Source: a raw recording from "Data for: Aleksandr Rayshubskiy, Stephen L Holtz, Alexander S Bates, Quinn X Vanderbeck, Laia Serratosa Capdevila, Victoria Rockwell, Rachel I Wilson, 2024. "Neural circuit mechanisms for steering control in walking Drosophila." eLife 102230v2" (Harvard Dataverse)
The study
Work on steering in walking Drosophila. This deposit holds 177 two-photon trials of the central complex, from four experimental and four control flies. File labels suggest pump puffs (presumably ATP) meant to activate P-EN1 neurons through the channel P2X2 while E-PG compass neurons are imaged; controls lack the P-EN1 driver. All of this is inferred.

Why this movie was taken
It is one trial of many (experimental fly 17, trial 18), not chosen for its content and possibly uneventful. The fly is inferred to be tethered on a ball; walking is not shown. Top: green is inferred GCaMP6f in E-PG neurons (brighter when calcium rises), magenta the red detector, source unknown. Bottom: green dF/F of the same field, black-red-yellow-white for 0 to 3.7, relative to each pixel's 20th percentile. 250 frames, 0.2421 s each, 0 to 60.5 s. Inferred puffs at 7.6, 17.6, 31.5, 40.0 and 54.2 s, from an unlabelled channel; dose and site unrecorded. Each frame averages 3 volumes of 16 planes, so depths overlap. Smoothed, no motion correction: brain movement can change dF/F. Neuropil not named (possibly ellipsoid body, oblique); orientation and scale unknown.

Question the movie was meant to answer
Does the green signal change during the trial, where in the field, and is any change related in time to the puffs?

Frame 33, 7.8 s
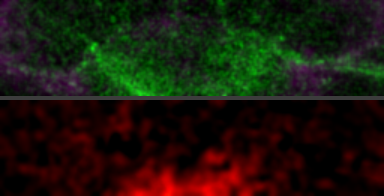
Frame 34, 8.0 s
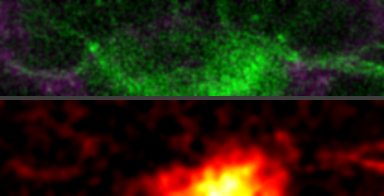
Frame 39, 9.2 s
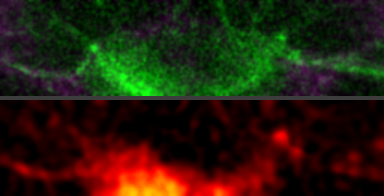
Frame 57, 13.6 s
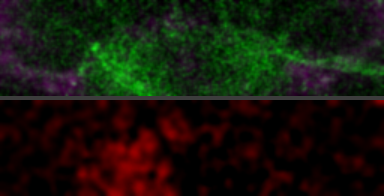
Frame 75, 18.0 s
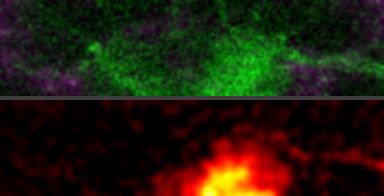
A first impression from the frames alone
After every puff the E-PG bump is re-seated on the side it last occupied before the puff. Seen: the last clear activity before the puffs was in or toward the limb opposite the recruited one. It lay there at 6.8, 17.3 and 39.8 s, weakly there at 29.9 s before fading, and weakly at the margin near it at about 53.3 s. After each driven response, activity reappears in that opposite limb (9.2, 21.4, 33.5, 42.3 and 58.3 s). Established: published work reports that flies can steer to bring a displaced compass bump back toward a goal heading. Inference: the return could be corrective steering, a persisting heading input, or rebound opposite the driven sector. The notes treat the handover as generic re-seating and do not stress the match to the earlier side. The opposite limb may simply be the fly's usual heading, and five events cannot separate these ideas.

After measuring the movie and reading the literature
Fly compass often returns after an imposed shift
After a puff shoves the fly's internal compass signal to one place, the signal came back to its earlier side in 9 of 13 scorable cases, which the source paper already reports and explains by the fly steering back, but these movies alone cannot tell that from a favourite heading.

The E-PG bump is the fly's compass needle. The decisive test, whether the fly turned as the bump came back, cannot be run because walking is not shown. A second test, whether the bump follows its last position or merely its habitual one, was run and does not support the claim: at the looser threshold the pre-puff side equals the movie's commoner side in all 13 scorable experimental puffs, so the two ideas cannot be separated, and one control scores as high, 5 of 6.

What is seen is sound. Each of five puffs throws the bump into the same image-right limb within half a second. Raw green shows it and drift is at most half a pixel. Averaging volumes and overlapping planes, with the lower ring cut off, blurs angle and path, but would not create side changes locked to puffs.

The return is less neat than described. Left activity appears after 5 of 5 puffs, 1.6 to 3.9 s later. But before 31.5 s the last clear activity was on the right, and afterwards a left flicker gives way to the right limb. By a uniform rule the bump's first later position matches its earlier side after 3 of 5 or 5 of 5 puffs, depending on threshold; the 5 include that right-to-right case. The left side is also simply favoured: 77% of visible quiet frames, and two thirds of puff-free windows contain a left episode.

Across four experimental movies from two flies, same-side return is 9 of 13 or 9 of 11 scorable puffs, with 3 or 5 of 16 unscorable. In fly 23, driven at the bottom margin both times, the bump came back right in one trial and left in the other. That weighs against rebound at a fixed offset, but it is two trials of one fly.

The source paper reports this phenomenon. Microstimulating PEN1 makes the bump jump; a measured compensatory turn brings it back in 40% of trials, and the captions for Fig. 4C1 and 4E describe returning, non-returning and example trials. Its Methods add that jumps went to a stereotyped place and that puffs were timed by hand for large jumps, while coincidental jumps in controls returned in 35%. So starting opposite the driven sector may be partly built in, although my timing test did not reach significance (p=0.13). Green et al. 2019, credited for the earlier finding, could not be opened; visual displacement gives similar corrective returns.

Seen: driven displacement and frequent, imperfect return. Untested: the cause. Nothing is left as new.

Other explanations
1) Habitual heading plus selected puff times, with no memory of the last position (about 30% as the whole account). For: predictions identical to the claim at 0.25; left 77% of visible quiet frames; Methods say the bump jumped to the same place and ATP was manually timed to maximise jumps; coincidental jumps in controls returned in 35% against 40% in experimental flies. Against: in this movie pre-puff bias did not beat random quiet times (p=0.13), so selective timing is stated by the authors but not demonstrated here. A habitual heading may itself be the goal, so this overlaps with steering.
2) Rebound at a fixed offset from the driven sector (about 5%). Against: both fly 23 trials are driven at the bottom margin, yet first returns go right in trial 15 (2 of 3) and left in trial 02 (3 of 3 at 0.25). This is two trials of one fly with a cut-off ring, so it is weak.
3) Persisting heading input pulling the bump back without a turn (about 5%): untestable without ball data.
4) Imaging or projection artefact as cause of the side changes (under 2%): drift at most 0.5 px, and side changes are visible in raw green. But averaging 3 volumes and 16 overlapping planes with a cut-off lower ring blurs exact angle and path: left/right is supported, 'same position' is not.

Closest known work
PMC12279373 (opened) is nearest: same dataset, manipulation and result, plus whole-ring decoding, ball rotation and DNa02 recordings. Nothing is left as new here. PMC10881393 (opened passages): virtual 90-degree rotations shift the EPG bump and flies turn back; visual displacement, not PEN1 stimulation. PMC10881397 (opened passages): cue jumps scored as corrected when heading returns; visual displacement. Green et al. 2019, PMC7688015 (tried, not open): known only through the source paper's citation for PEN1-driven jumps followed by compensatory turns. PMC6320684 (tried, not open). PMC5440168 (abstract only): neurons conjunctively encoding heading and angular velocity.

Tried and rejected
Pseudo-puff null with the uniform rule: impossible in the main movie, whose puffs leave no qualifying time; in fly17_trial01 24 same, 0 opposite, in fly23_trial02 1 same, 5 opposite at 0.25 (overlapping times), so same-side persistence without any puff is common in one trial and not in the other. Angular kymograph unreliable at the cut-off edge and failed for the control. The left-right profile misses fly 23's bottom-margin response, so separate ROIs were used. The formal pre/post angle test was not run: truncated ring, too few independent events. Motion rejected. fly19_trial11 unusable. My earlier looser counting of repeats is replaced by the a check rule.

